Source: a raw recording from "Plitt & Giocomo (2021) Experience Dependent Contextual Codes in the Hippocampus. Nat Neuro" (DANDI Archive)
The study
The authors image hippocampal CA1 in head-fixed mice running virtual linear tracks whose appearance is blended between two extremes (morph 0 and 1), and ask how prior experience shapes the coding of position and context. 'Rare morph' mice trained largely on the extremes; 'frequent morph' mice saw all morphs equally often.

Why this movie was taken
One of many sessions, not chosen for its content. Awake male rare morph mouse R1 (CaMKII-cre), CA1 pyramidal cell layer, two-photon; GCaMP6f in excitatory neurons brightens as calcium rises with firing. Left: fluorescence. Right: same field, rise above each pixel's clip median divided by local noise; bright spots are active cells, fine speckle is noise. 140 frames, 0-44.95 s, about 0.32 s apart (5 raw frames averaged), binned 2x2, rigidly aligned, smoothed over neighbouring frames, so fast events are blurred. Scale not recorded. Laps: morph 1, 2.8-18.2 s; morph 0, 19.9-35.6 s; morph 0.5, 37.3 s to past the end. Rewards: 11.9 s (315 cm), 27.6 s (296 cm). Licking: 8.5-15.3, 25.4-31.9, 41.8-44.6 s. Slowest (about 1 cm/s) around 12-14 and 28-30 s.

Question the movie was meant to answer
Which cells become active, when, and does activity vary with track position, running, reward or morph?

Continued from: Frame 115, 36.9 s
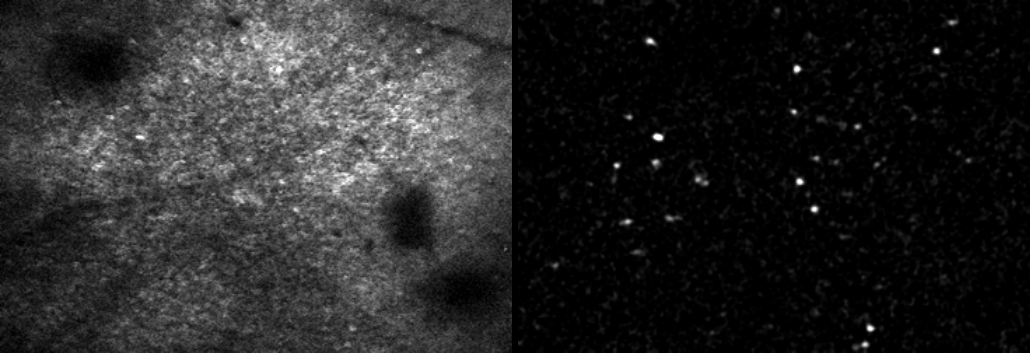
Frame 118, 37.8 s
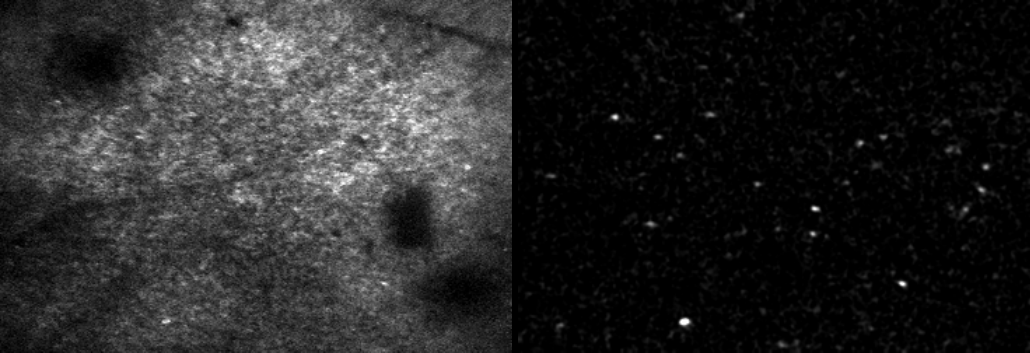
CA1 carries part of its between-lap ensemble across the start of morph 0.5 at 37.3 s, then swaps it for new cells within half a second. About half of the strong somata of 36.9 s are already faint or gone by 37.2 s, so their firing probably ended before the track began. Two others stay bright to 37.5 s, outlasting their neighbours, then drop at 37.8 s, one nearly to background. Because both were active before the lap, the new scene did not recruit them.

One of these two also bridged the start of morph 0 (19.4-20.0 s), and another cell seen just after that start (20.0-20.4 s) brightens again at 37.5 s. The passage from gap to track therefore reuses a few of the same cells in morph 0 and morph 0.5. None of them fired at the start of morph 1, which the mouse reached from a slower run.

Two distant somata, barely detectable or faint at 37.5 s, are strong by 37.8 s and visible in raw fluorescence. A third brightens beside a fading cell. These could have fields at the track start or respond to scene onset. The clustered ensemble of morph 0 emerged about a second into the lap, so it is too early to say whether the blended track reactivates it.

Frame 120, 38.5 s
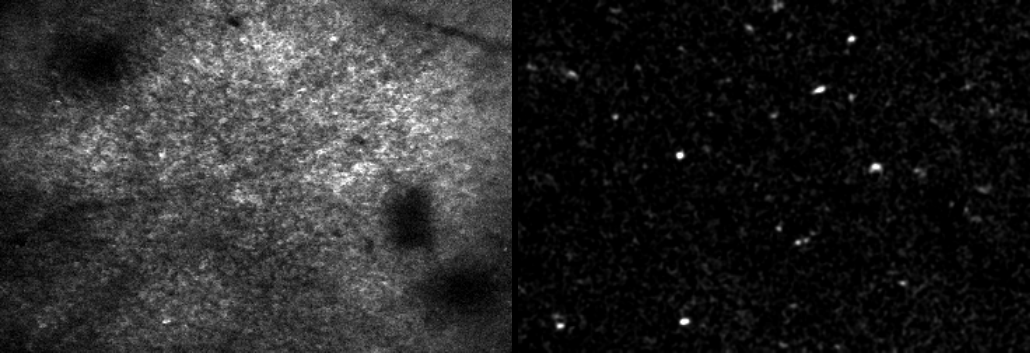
CA1 recruits a fresh, widely scattered ensemble about a second into morph 0.5, while most of the cells active at 37.8 s drop out. Two somata that were faint or undetectable at 37.8 s are already strong by 38.2 s. Three others climb more gradually to strong at 38.5 s, so the recruits probably start or build up their firing at slightly different times rather than sharing one burst.

Of the two distant cells recruited together by 37.8 s, one is faint by 38.5 s, while the other stays among the strongest and dims only slightly, probably because it fired longer. Another soma holds until 38.2 s and then falls.

The dense neighbourhood that fired together in morph 0 at this position (about 70 cm) does not return as a group, but it is not wholly absent: one strong cell at its edge is active again and a second member is weakly so. The strong one fired at about the same place in all three morphs, so it behaves like a place cell that ignores the context change. A further recruit had fired only in morph 1, at about 100 cm. The blended track thus calls up a few cells from each extreme among mostly new ones.

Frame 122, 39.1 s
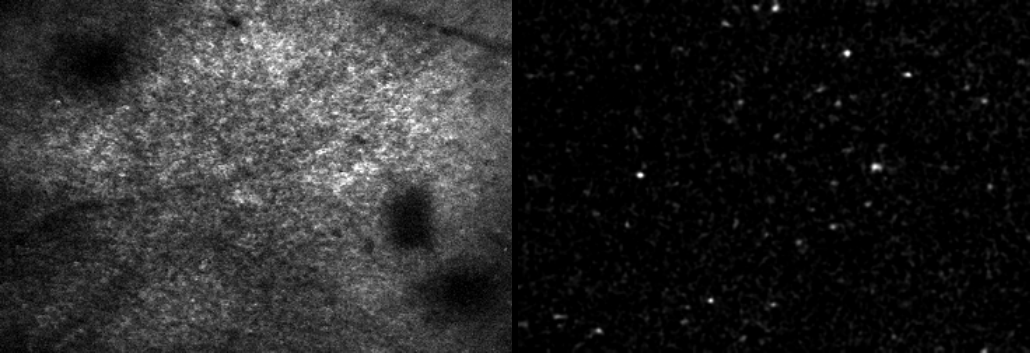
CA1 turns over its ensemble again about 1.8 s into morph 0.5 and ends up with a smaller, weaker one. Of the half dozen strong somata of 38.5 s, two drop to faint by 38.8 s, while others hold longer and are faint or gone by 39.1 s. One outlasts them, still strong at 38.8 s and only dimming at 39.1 s, so it probably fired later or longer. Its crescent shape fits GCaMP6f filling the cytoplasm around a darker nucleus.

Replacements start at different times. One soma rises beside a fading neighbour at 38.8 s, with both visible together, so these are two cells. Three scattered others are faint or barely detectable then and clear by 39.1 s, while a cell at the field's edge peaks at 38.8 s.

This again fits short, overlapping place fields. One of the cells clear at 39.1 s, about 106 cm along, had fired strongly over roughly 50-105 cm in morph 1 and only weakly in morph 0, so part of the morph 1 sequence may be returning. The thinning recalls morph 0 at a similar time more than morph 1, but cell number says nothing about which map is active.

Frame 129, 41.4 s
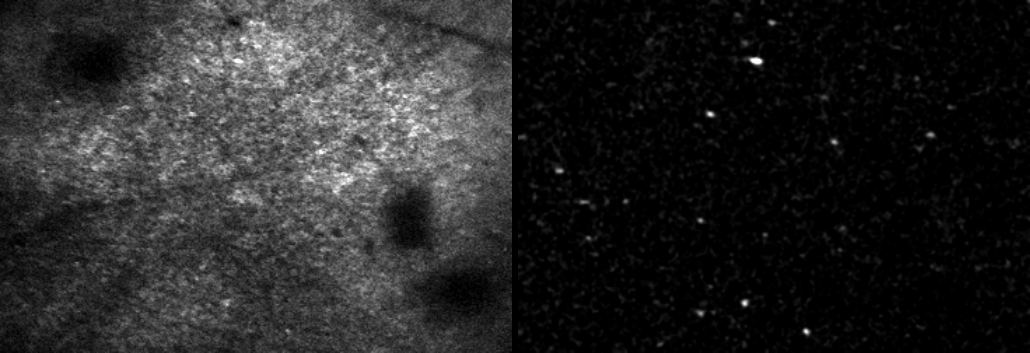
CA1 rebuilds a wider ensemble within half a second, then lets it run down before licking starts at 41.8 s, so the thinning at 39.1 s was only a dip, as at a similar stage of morph 0. Several cells become strong at 39.5 s and more join by 39.8 s, giving about ten scattered active somata. Most fade by 40.7 s. Only about three cells are strong at 41.1 s. One soma, bright at 40.7 s, fades while its immediate neighbour appears, and both are visible together before the neighbour becomes the strongest signal at 41.4 s, so these are two cells, consistent with adjoining place fields.

Some of these cells are familiar. A central soma active at 39.8-40.4 s fired at about 160-190 cm in morph 1 and does so again here, and two or three others, including one strong at 41.4 s, also repeat their morph 1 positions. Repetition at the same place after a different lap is better evidence for place fields than turnover alone. Few cells of morph 0 return over this stretch, so the blended track here resembles morph 1 slightly more, though most of its active cells belong to neither earlier lap.

Again, licking cannot cause the decline. The mouse licks about 45 cm earlier than before, near 216 cm against about 261 cm on both extremes, and it ran no faster to get there, so it may have expected reward sooner on the ambiguous track.

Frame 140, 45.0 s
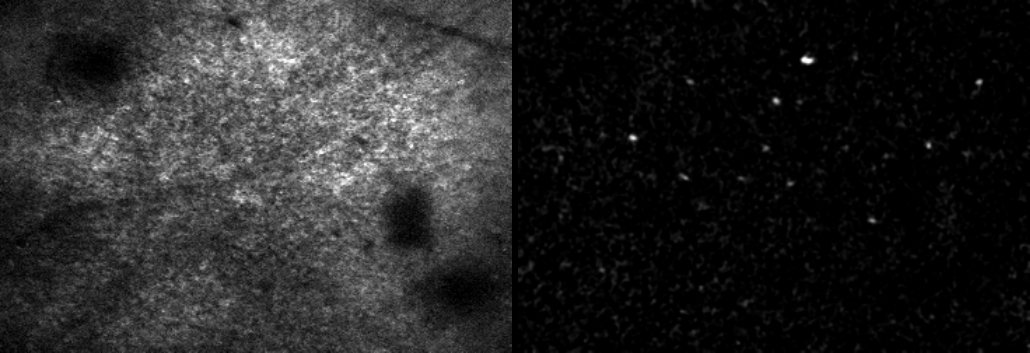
CA1 enlarges its ensemble around lick onset at 41.8 s, thins to a single strong soma, then rebuilds before the bout ends. About half a dozen somata are strong by 42.0 s. Several were already visible at 41.4 s, so licking did not start them. Most fade by 42.7 s, when new cells appear. One of these also fired at about the same place in morph 1 (8.1 s, 255 cm; here about 240 cm), extending the partial repeat of that lap's sequence. One strong soma gives way to its touching neighbour at 43.3 s, with both briefly visible, so these are two cells. The neighbour is the only strong signal at 43.7 s. By 44.3 s another soma is strong and several weaker, scattered ones have joined. Two of them strengthen by 45.0 s.

The mouse has slowed to about 12 cm/s and is still near 250 cm, short of where the earlier rewards came (315 and 296 cm). No reward is recorded, so brief thinning needs neither reward nor a full stop. The longer silences after the two rewards therefore probably reflect reward, near-stopping or both. Turnover recurred throughout the clip, and a minority of cells repeated their positions across laps as place cells would, but one lap per extreme and part of a blended lap cannot establish fields or morph preference.

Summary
CA1 pyramidal neurons fire when enough excitatory input converges on them, while inhibition helps keep most neighbours silent. GCaMP6f reports each burst as a calcium rise that outlasts the spikes. The sheet stayed sparse, from none to about a dozen strong somata, and membership was mostly replaced within about a second. Three cells were strong at 0.0 s, and about a dozen by 4.2 s in morph 1. Activity passed on with staggered, overlapping onsets and thinned to about four strong cells at 9.4 s, just after lick onset. About half a dozen cells rose together at 12.0-12.3 s, just after the first reward. After both rewards the sheet nearly fell silent (13.6-15.2 s and 29.1-32.0 s), then recovered as running resumed. Gaps between laps were busy (18.8-19.7 s and 36.9 s) and shared a few cells. Morph 0 recruited a clustered group at 21.0 s, which collapsed by 21.7 s. Morph 0.5 recruited scattered cells instead (38.5 s), dipped to one strong soma at 43.7 s, and was rebuilding at 45.0 s.

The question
The movie answers partly. It shows which cells become active and when: small, mostly different groups succeed one another (0.0, 9.4, 21.0, 36.9 and 45.0 s). Position: staggered handovers (4.2-8.4 s, 22.3-24.3 s) fit place fields, and several cells of morph 1 fired again within about 40 cm of the same place in morph 0.5, for example at 6.1 and 40.1 s; one did so on all three laps (4.5, 21.0, 38.5 s). Running: the number of active cells fell with speed (rank correlation about 0.7 over two-second steps), but mainly through the two near-stops, where reward coincides; among running periods the link was weak. Reward: no strong cell was shared by the two rewards. Licking alone does not sustain activity. Morph: almost no cells fired at matching positions in morphs 1 and 0, as separate maps would predict, and morph 0.5 weakly resembled morph 1 after an opening shared with morph 0. With one lap per extreme this is suggestive only. Laps can match far better: in another recording from this mouse, a morph 0.5 lap closely repeated the morph 1 lap before it.

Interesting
1. About eight nearby somata became active almost together at 21.0 s. The surrounding tissue did not shift, so movement is unlikely, but chance remains possible and confidence in real clustering is low. Most did not return at the same place in morph 0.5. Test whether the cluster recurs on other morph 0 laps, against shuffled cell positions.

2. At least four cells fired late in both later gaps (18.8-20.0 and 36.5-37.5 s), and a fifth just after both track starts. They may follow distance, time or the coming track start. I am fairly confident of the repeat, not of its cause. Test by varying gap length and visual input while measuring running.

3. One cell stayed strong from 28.8 to 30.7 s, dimming by 31.0 s, while nearly all others were silent and the mouse barely moved. It was silent at the first reward, so it is no general reward signal; it may mark this stop in morph 0. Sustained firing is likely, its meaning uncertain. Test by moving or omitting reward in each morph.

4. The mouse licked about 45 cm earlier in morph 0.5 (near 216 cm) than on either extreme (about 261 cm), though it ran no faster. It may have been less certain where reward lay. One lap is weak evidence; compare lick positions across many blended laps.

